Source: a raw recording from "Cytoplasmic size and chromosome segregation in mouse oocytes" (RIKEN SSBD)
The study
The authors halve or double the cytoplasm of mouse oocytes, film controls alongside, and test whether cytoplasmic size affects the acentrosomal spindle and chromosome segregation in meiosis I.

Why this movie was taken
It is one of many raw recordings from that comparison, not chosen for what it shows. Whether this oocyte is halved, doubled or control was not recorded, nor was its stage at the first frame. Left panel: confocal fluorescence, a maximum projection of 11 planes 4 µm apart, so depth is lost and signal outside the stack is missed. Green (EGFP) is probably spindle microtubules and magenta (mCherry) probably chromosomes; both are inferred. Right panel: transmitted light, middle plane only. Each panel is 53 µm wide, 0.119 µm per pixel, and shows only part of the cell. There are 162 frames about 5.17 min apart, from 0 to 832 min; 38 are missing and black. Jumps of the whole field are probably the microscope re-centring. Images are smoothed, gamma 0.8, with fixed contrast per channel, so a weak channel may be mostly background; bleaching is uncorrected.

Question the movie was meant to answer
How do the spindle and chromosomes behave over time during meiosis I, and does this depend on cytoplasmic size?

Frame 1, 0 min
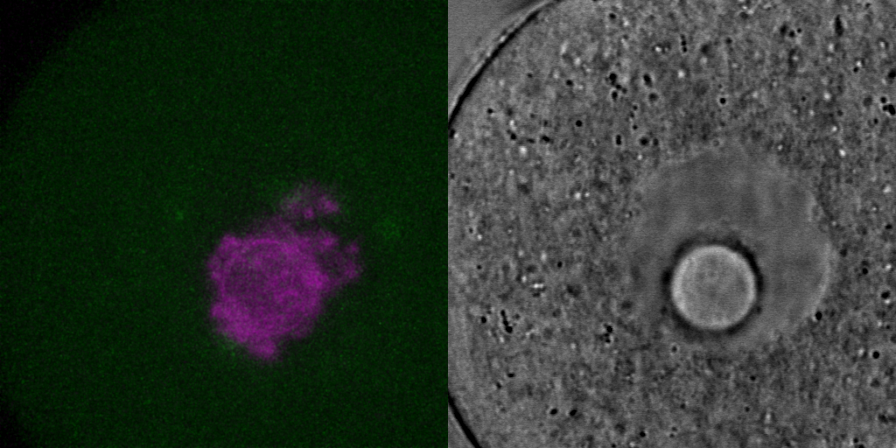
This is a fully grown mouse oocyte in prophase I arrest: its germinal vesicle, the large nucleus, is still intact as a smooth, organelle-free area about 23 µm wide, set in granular cytoplasm and holding one compact nucleolus about 10 µm across. The chromatin, presumably the mCherry signal, gathers around that nucleolus with a rim tracing its edge, and a few clumps reach out into the nucleoplasm. This resembles the "surrounded nucleolus" state, which in other work marks transcriptionally quiet oocytes competent to mature.

The presumed microtubule reporter is diffuse through the cytoplasm with no spindle; a few faint specks could be microtubule-organizing centres, but they barely exceed background.

When arrest is released, Cdk1 activity normally rises, the nuclear envelope breaks down and chromosomes condense into bivalents. Lacking centrioles, the oocyte builds its spindle from many organizing centres and from microtubules nucleated near chromosomes. The bivalents align, the spindle moves to the cortex, and homologs separate as a small polar body is extruded.

The experiment asks whether cytoplasmic volume, which also dilutes nuclear factors released at breakdown, changes spindle assembly and the fidelity of segregation. This oocyte's size class is unknown, and the cell extends beyond the field.

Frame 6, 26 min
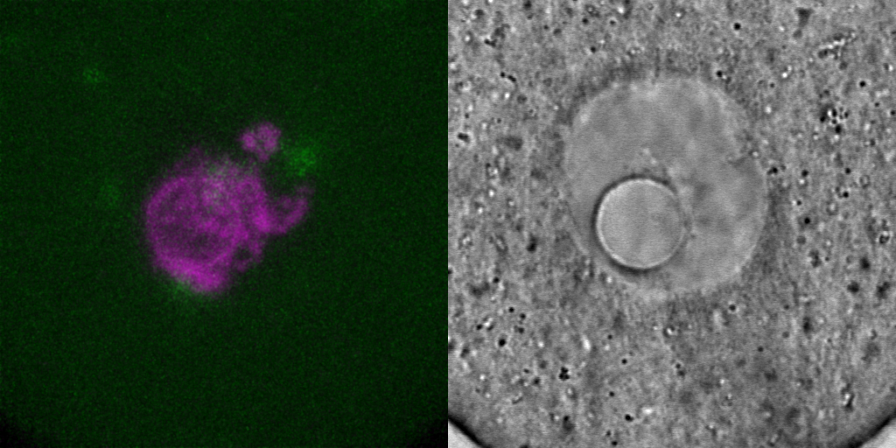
The oocyte appears to be leaving arrest: microtubule nucleation is rising around a germinal vesicle that has not yet broken down. The faint specks noted at the start now look more convincingly like microtubule-organizing centres. One beside the outlying chromatin clump brightens steadily, most clearly from 16 min, and it lies at the nuclear margin. Others sit at that margin or overlap the chromatin, probably above or below the nucleus in this projection, and a weaker one lies out in the cytoplasm. Rising Cdk1 and Plk1 activity, which in other work recruits nucleating factors to these centres, is a likely cause.

The chromatin is probably starting to condense. By 26 min the rim around the nucleolus is sharper, the outlying clump is more compact, and a curved strand stands out, though rotation or focus could contribute. The nuclear edge stays distinct and the nucleolus remains about 10 µm wide, so neither has disassembled. No spindle has formed.

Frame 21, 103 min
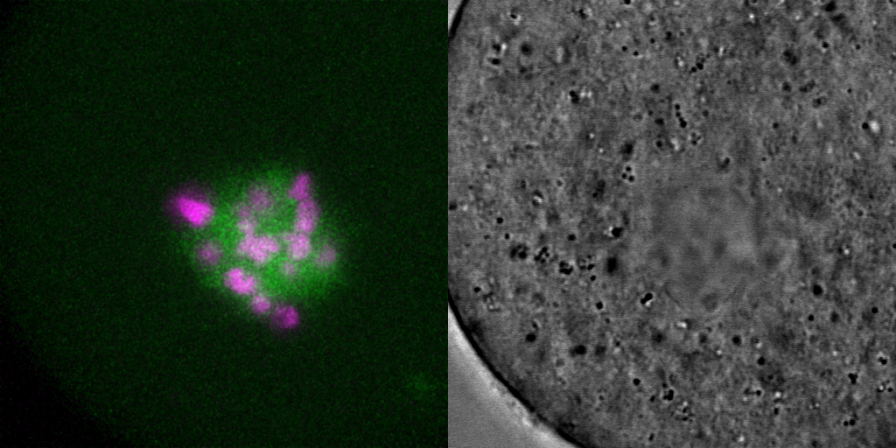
The oocyte has committed to meiosis I: its germinal vesicle broke down between 52 and 62 min, and a microtubule ball is now assembling among the chromosomes. At 52 min the nucleolus was still whole, though the nuclear outline had become less regular. Ten minutes later both had disappeared, leaving a vague organelle-poor patch, and the chromatin had collapsed into dense, bright clumps. Cdk1 phosphorylation of lamins, pores and nucleolar proteins is the likely trigger.

Microtubules lagged behind by only a few minutes. The foci seen at 26 min faded by about 40 min and were barely detectable at 62 min, so that early rise was not sustained and may partly have reflected focus. At 67 min several small foci lie among and beside the chromatin clumps; by 72 min microtubules fill the chromatin mass, and by 78 min they taper to one point. Ran-GTP around chromosomes, and organizing centres, probably drive this growth. At least one faint focus still lies apart in the cytoplasm.

By 103 min the ball is about 17 µm across with no clear poles, and the chromatin has resolved into separate bodies, probably bivalents, several at its edge and one outlying. They are not aligned.

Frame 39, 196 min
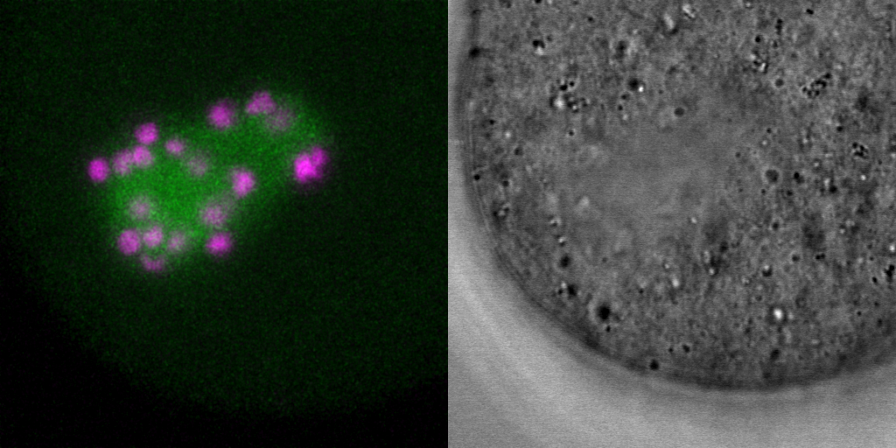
The oocyte is turning its microtubule ball into an elongated spindle, while its chromosomes move outward and stay unaligned. Up to 150 min the mass stays compact, about 20 µm across, and takes in the outliers still protruding at 119 min. By 181 min it is roughly 30 µm long and 14 µm wide. Antiparallel sliding by kinesin-5 and sorting of organizing centres toward opposite ends probably drive this in other oocytes; neither is visible here.

The bivalents now sit mostly around the spindle surface, some near its ends, leaving the core chromatin-poor. In other work, chromosome arms are pushed out this way before forming a belt and congressing, but no belt is clear here. The curved bodies at 150 min fit homologs held by chiasmata.

By 196 min the spindle is bent, with one broad end and one narrower, and neither pole is focused, so bipolarity is incomplete. The broad end lies nearer the cortex, but elongation could explain that without migration.

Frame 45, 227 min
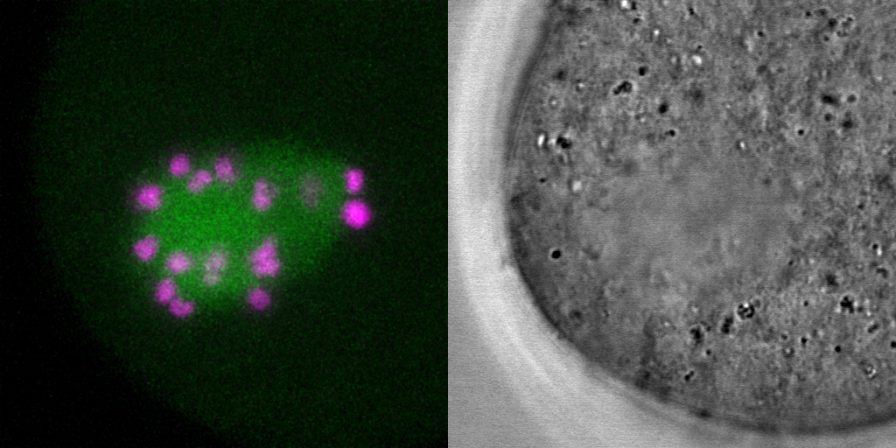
The oocyte is remodelling its spindle rather than steadily lengthening it, and bipolarity remains incomplete. The bent microtubule mass shortens and broadens modestly, from about 29 by 14 µm at 181 to 202 min to about 27 by 17 µm at 227 min, so the elongation noted earlier has partly reversed, at least in projection. Unbalanced outward sliding, unsettled poles or rotation of the spindle could each explain this.

Most bivalents now surround the dense microtubule core of the broad part, a ring clearest at 212 to 217 min. This could be an early prometaphase belt seen obliquely, but a surface shell of chromosomes would look similar. Several two-lobed bodies fit paired homologs.

At the narrow end, a large and a small chromatin body start touching and are clearly apart by 227 min. They are probably unaligned bivalents shifting independently; nothing suggests anaphase. The broad end stays about 9 µm from the nearby cortex, so spindle migration is not evident.

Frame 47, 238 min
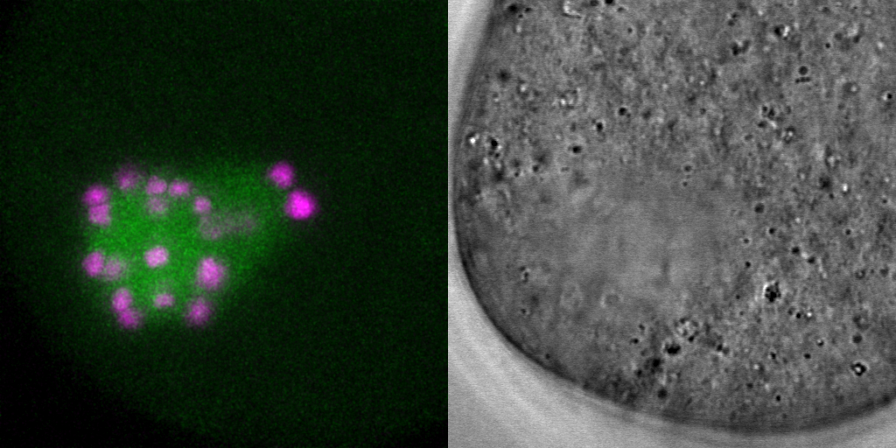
The oocyte is still in prometaphase, with its spindle one-sided and its bivalents shuffling rather than congressing. The presumed microtubule signal stays densest in the broad part, which now looks more blunt-ended. It thins into a dim taper reaching toward the two outlying chromatin bodies, so the whole resembles a wedge more than a symmetric bipolar spindle, at least in projection.

Several bivalents change place relative to their neighbours within minutes. One now overlaps the dense core and those along one flank shift inward, so the ring at 212 to 217 min did not mature into a clear belt. Kinetochores making and losing side-on or unstable attachments, plus motor forces on the arms, could cause this; a slight spindle rotation may add to it.

The two outliers remain beyond the narrow end, the smaller swinging partly around the larger. Nothing draws them in yet, and both lie on the same side, which does not suggest homolog separation. The gap between the broad end and the nearby cortex narrows slightly, from about 9 to about 7 µm. This could be the start of an approach to the cortex, or a small turn of the spindle or the whole cell.

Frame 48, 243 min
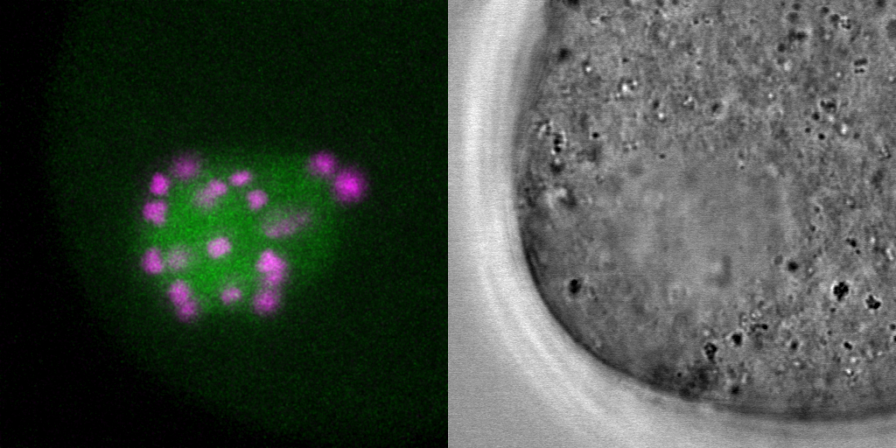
The oocyte remains in prometaphase, but its spindle is becoming rounder and more even while the two outlying bivalents shift slightly inward. Once the shift of the whole field is discounted, both outliers lie about 1 to 2 µm closer to the central chromosomes, the smaller having moved more. This is the first hint of their recapture, perhaps by microtubules that contact their kinetochores or arms. One interval is not enough to separate that from spindle contraction, rotation or drift.

The presumed microtubule signal now fills more of the former taper, so the wedge shape has softened slightly, to about 23 by 17 µm. Microtubule growth or sliding into that region would do this, as would a slight change in tilt. An elongated chromatin body there has become more distinct, probably through movement in depth or reorientation.

The other bivalents largely keep their scattered arrangement, with no metaphase plate, and the cortical gap does not narrow further in this interval.

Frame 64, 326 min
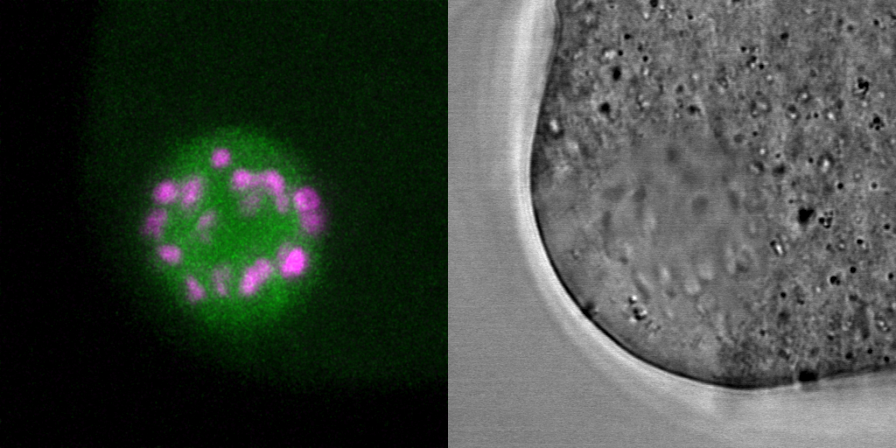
The spindle has recaptured its two outlying bivalents, and the oocyte now holds its chromosomes in a ring, still in prometaphase. At 269 min only one body protruded. By 284 min none did, which supports the inward movement suspected at 243 min. Capture by microtubules or motor transport probably drew them in, though the spindle filling in toward them may have helped.

By 284 to 300 min most bivalents surround a chromatin-poor microtubule core, resembling a prometaphase belt seen obliquely; in mouse oocytes chromosomes normally move along the spindle surface to the rim of the future equator (PMC12457643). A surface shell remains possible. By 310 min microtubules extend several micrometres beyond the chromosomes on two opposite sides, and at 326 min the mass measures about 21 by 24 µm. This could be early pole growth along a foreshortened axis, but no focused poles or metaphase plate are visible.

The spindle now lies closer to the cortex: its edge comes from about 7 to 4 µm away, and the centre of its chromosomes moves about 3 µm the same way, so expansion alone does not explain it. Smooth, organelle-poor cytoplasm reaches that cortex, which bulges slightly more. Actin-driven migration would fit, but rotation or the changing cell outline could contribute in projection.

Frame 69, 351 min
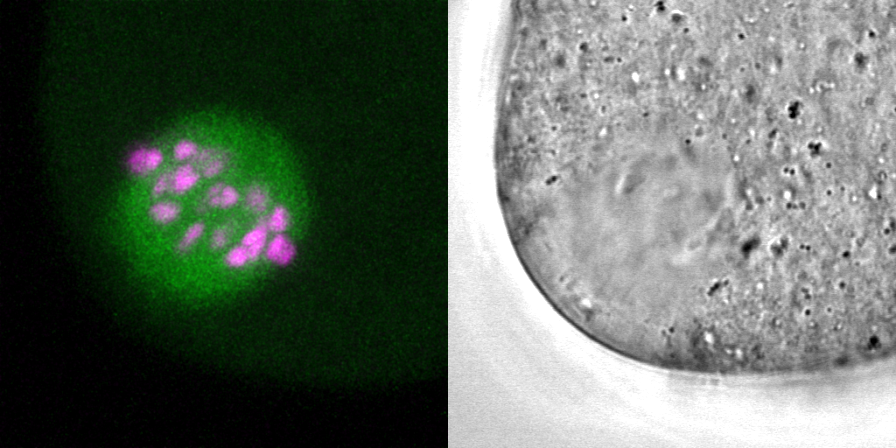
The oocyte is gathering its bivalents into a belt across the middle of a spindle that now looks bipolar. The ring, roughly 21 by 18 µm at 326 min, flattens progressively into a band about 23 µm long and 9 to 10 µm wide by 351 min. Microtubules extend beyond both faces, one toward the nearby cortex and one toward the cell interior.

This favours the oblique prometaphase belt suggested earlier over a surface shell, since a shell should not project as a band from any angle. Spindle rotation toward a side view could explain much of the change, with chromokinesins and kinetochore motors probably adding true congression.

A large chromatin body appears at one end of the band by 331 min, protrudes at 341 min and remains at the edge; it probably came into view from another depth. Bivalents are still staggered, so this is not yet a tight metaphase plate.

The spindle remains about as wide as long, with broad, unfocused poles, and shows no net approach to the cortex.

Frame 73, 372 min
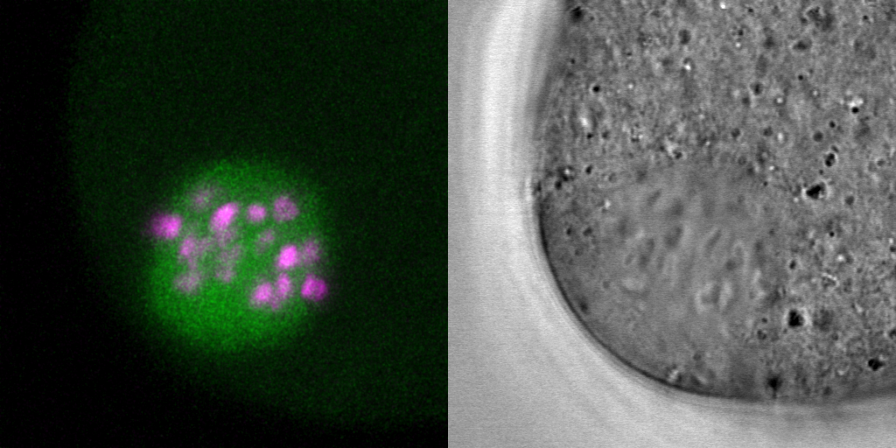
The oocyte has not tightened its belt into a metaphase plate. The bivalents stay in a narrow, staggered band at 357 to 362 min, then spread by 367 min into an open oval, about 22 by 15 µm at 372 min, with gaps between many of them. Rotation of the spindle back toward an oblique view is a likely cause, because the bodies fan out together. Bivalents oscillating on unstable kinetochore attachments could also loosen the belt. This makes it likelier that the flattening reported at 351 min owed more to viewing angle than to true congression.

Two bodies still mark opposite ends of the belt, but there is no sign of homologs parting, so the oocyte remains in prometaphase.

The microtubule mass stays nearly spherical, about 22 µm across and without focused poles. Its chromosome-poor cap toward the cortex is now deeper than the opposite one. The spindle centre lies perhaps 1 to 2 µm nearer that cortex, but the gap has fluctuated by as much since 326 min, so this interval adds no clear further migration.

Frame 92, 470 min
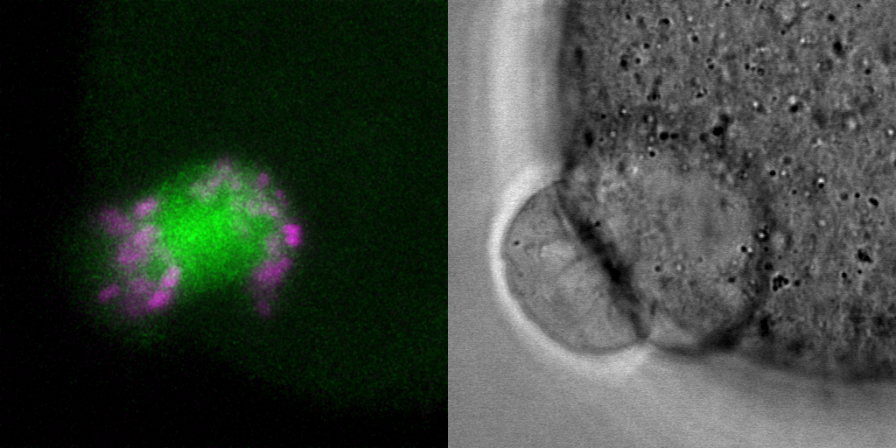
The oocyte has ended its long prometaphase and, between 455 and 470 min, separated its homologs and begun pushing out a polar body. From 403 min its bivalents form a tilted band that narrows to about 9 µm, opens again near 424 min and narrows once more. Many bodies are stretched along a shared axis, as expected when homologous kinetochores are pulled toward opposite poles. The band is still staggered at 455 min, so anaphase probably began without a tight plate.

The spindle lies near the cortex throughout and edges about 2 µm closer between 424 and 455 min, almost touching it.

At 460 min the bodies have split into two loose rows inside a smooth cell outline. By 465 min the sets lie about 15 µm apart and a protrusion holds the outer one. Two bodies of the inner set trail behind it, then can no longer be told from it by 470 min. APC/C-driven separase activation, cutting arm cohesin, would explain this abrupt split. In other work, falling Cdk1 activity also triggers actin that pushes the anaphase spindle into the cortex and makes it protrude (PMC6168559), which fits protrusion only after homologs part.

Between 465 and 470 min microtubules condense sharply between the sets, probably a central spindle helping position the contractile ring. A furrow or membrane marks the protrusion's base, but complete abscission is unproven.

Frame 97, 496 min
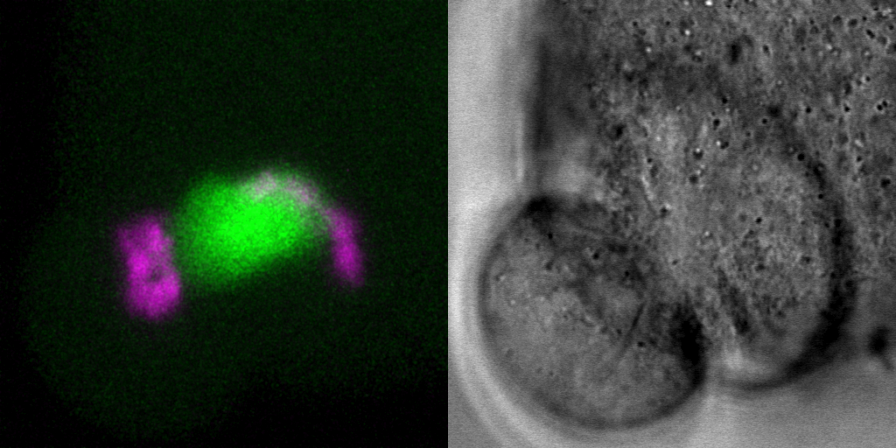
The oocyte is in late anaphase I and still dividing: its homolog sets move further apart, from about 14 µm at 470 min to about 23 µm at 491 min. They read about 20 µm at 496 min, probably because the division axis has begun to tilt. Each set packs from distinct bodies into a continuous mass, a block inside the polar body and a curved plate inside the oocyte, and no laggard shows between them. Elongation of the central spindle probably drives the separation.

Microtubules brighten into a dense barrel between the sets, with almost none beyond them, as expected if antiparallel bundles are being stabilized as Cdk1 activity falls.

The protrusion swells from about 20 to 27 µm across. Cortical contraction driving cytoplasm outward, or actin pushing the spindle against the cortex, could do this. A second rounded, smoother lobe surrounds the inner set. Chromatin-derived Ran-GTP can make nearby cortex bulge in other oocytes, but overlap in depth could also explain it.

The barrel spans the cleft at about 12 µm wide without a narrow midbody, so the division is not yet complete.

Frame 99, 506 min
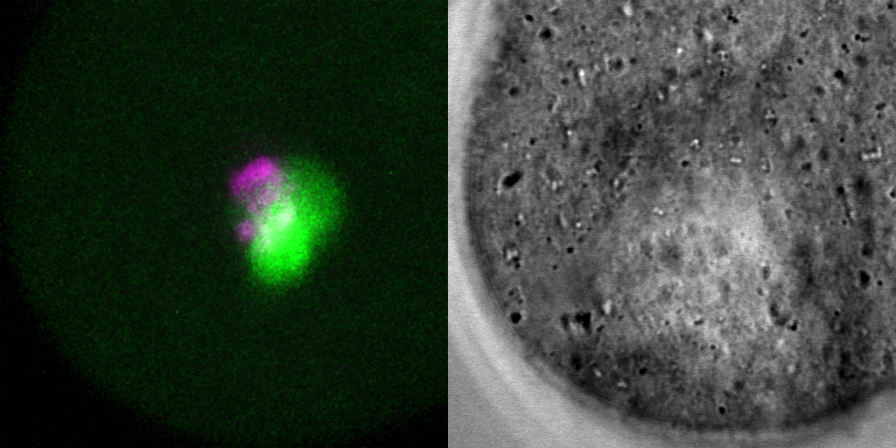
The oocyte has most likely rolled, so this interval says little about how its division progressed. Within 10 min the polar-body protrusion, the cleft and the inner lobe have all left view, replaced by a broad, smooth cortex. The spindle and chromatin now project at least 15 µm inside that outline. If the division axis now points steeply through the depth of the cell, the polar body would lie above or below the imaged middle plane. The smooth, organelle-poor patch around the spindle, roughly 20 µm wide, fits this. Polar-body reabsorption is possible, but would not easily explain so complete a change of outline; nor can a jump to another cell be excluded.

The presumed microtubules remain dense over about 16 by 11 µm, with chromatin partly overlapping them, as expected if the central spindle persists and is seen near end-on. Two homolog sets can no longer be told apart. One small chromatin body, about 3 µm wide, stands apart, but in this projection it cannot be called a laggard. Abscission remains unresolved.

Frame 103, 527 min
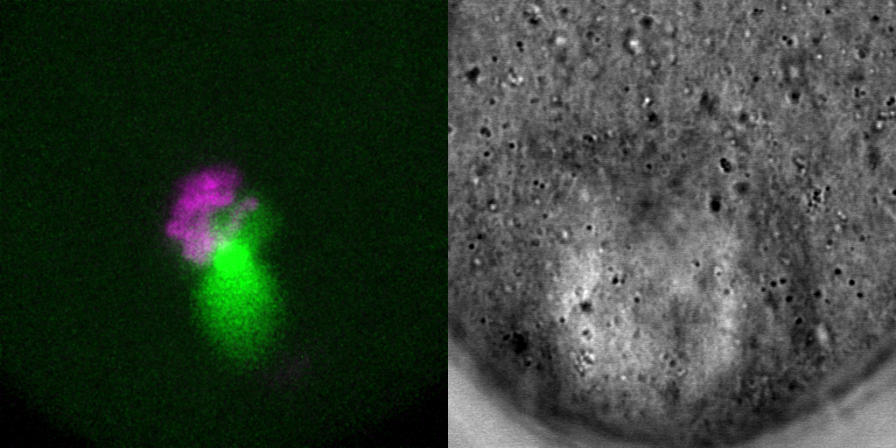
The oocyte now appears to be pinching its central spindle, as cytokinesis of meiosis I would do. The presumed microtubules, an unpinched barrel about 12 µm wide at 496 min, form an uneven hourglass with a dense focus about 4 to 5 µm across at its waist, already present at 522 min. An ingressing actomyosin ring probably squeezes antiparallel bundles together here, an early step toward a midbody, although tilt could exaggerate the narrowing and no furrow is visible in the middle plane.

Beyond the larger microtubule lobe, a very faint chromatin patch emerges by 527 min, roughly 20 µm from the bright set. It is probably the other homolog set, dim because it lies near or outside the stack's edge. This supports a rolled, persisting anaphase axis over polar-body reabsorption.

The bright set opens into a curved or ring-like plate about 12 µm across, and the small body isolated at 506 min now seems part of its edge, so it was probably not a laggard. Abscission remains unproven.

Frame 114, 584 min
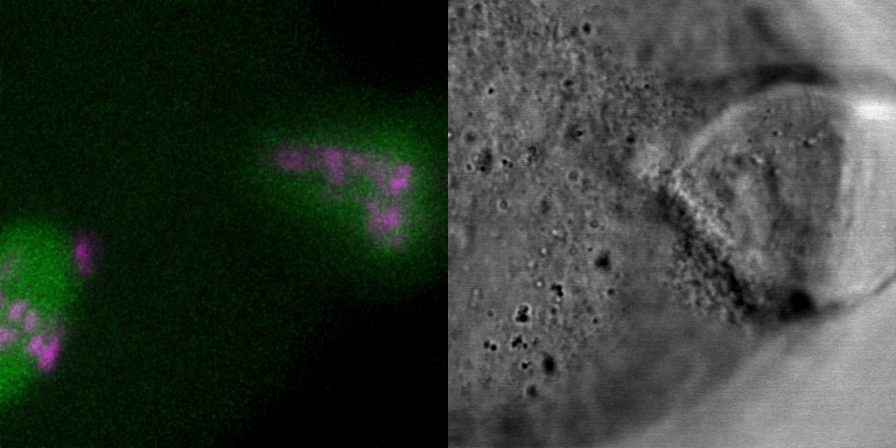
The oocyte has gone straight from meiosis I into meiosis II and is building a second spindle while its old central spindle comes apart. The pinched focus is gone by 548 min, leaving two microtubule masses: one fills the inner homolog set, which has opened into separate bodies, probably dyads; the other fades on the polar-body side. A thin microtubule link still joins their facing tips at 548 to 553 min and is almost at background by 558 min, which suggests that the midbody is being severed.

By 558 min the inner mass is a spindle about 25 µm long and 13 µm wide. No nucleus appears, consistent with rapid Cdk1 reactivation skipping interphase. By 574 min most dyads lie in a loose mid-spindle band, but one has sat near the end facing the polar body since 558 min and remains outside at 584 min, so alignment is incomplete.

From 564 min the polar body returns to view with an arc of chromatin, diffuse microtubule signal and a distinct boundary. This supports rolling and rules out the reabsorption considered at 506 min. Abscission is likely but unproven. The polar-body chromatin lies about 23 µm from the spindle centre at 564 min, about 31 µm at 574 min and roughly 40 µm at 584 min; the cell turning back into view probably accounts for much of that increase.

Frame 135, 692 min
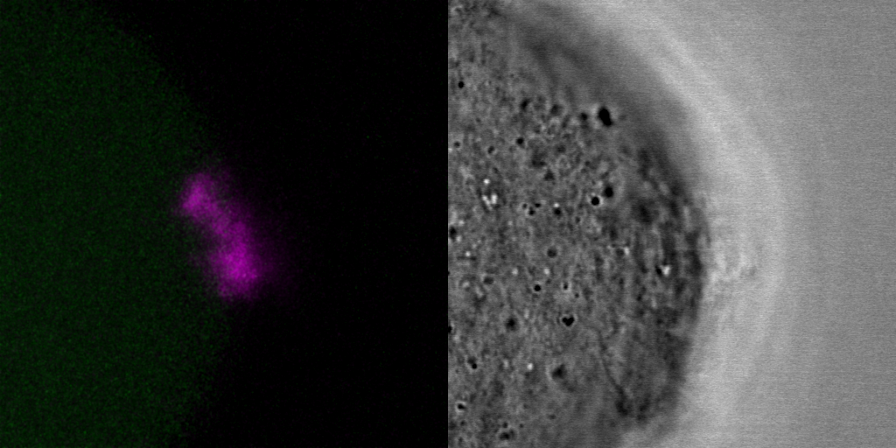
The first polar body dies in this interval. It ruptures between 641 and 651 min, while the oocyte beside it stays intact. From 595 to 631 min it is an irregular cell with a small bleb-like lobe facing the oocyte and diffuse presumed microtubule reporter around its clumped chromatin. By 641 min the lobe has gone and the polar body is a taut, smooth sphere about 27 µm across. Its size is close to that of the earlier body and lobe together, so it has mainly rounded up; any uptake of water was modest. A weakened or detached cortex would allow such rounding.

By 651 min the polar body has lost its smooth outline and nearly all its soluble reporter, leaving granular remains. Its chromatin keeps the same three-cornered shape, so membrane lysis fits better than a focus change. The chromatin then merges into a strip about 15 µm long by 692 min.

The oocyte keeps its faint diffuse reporter, so the two cytoplasms were almost certainly sealed apart, strengthening the case for completed abscission. In other work, first polar bodies often degenerate. The meiosis II spindle is out of view, so its alignment is unknown.

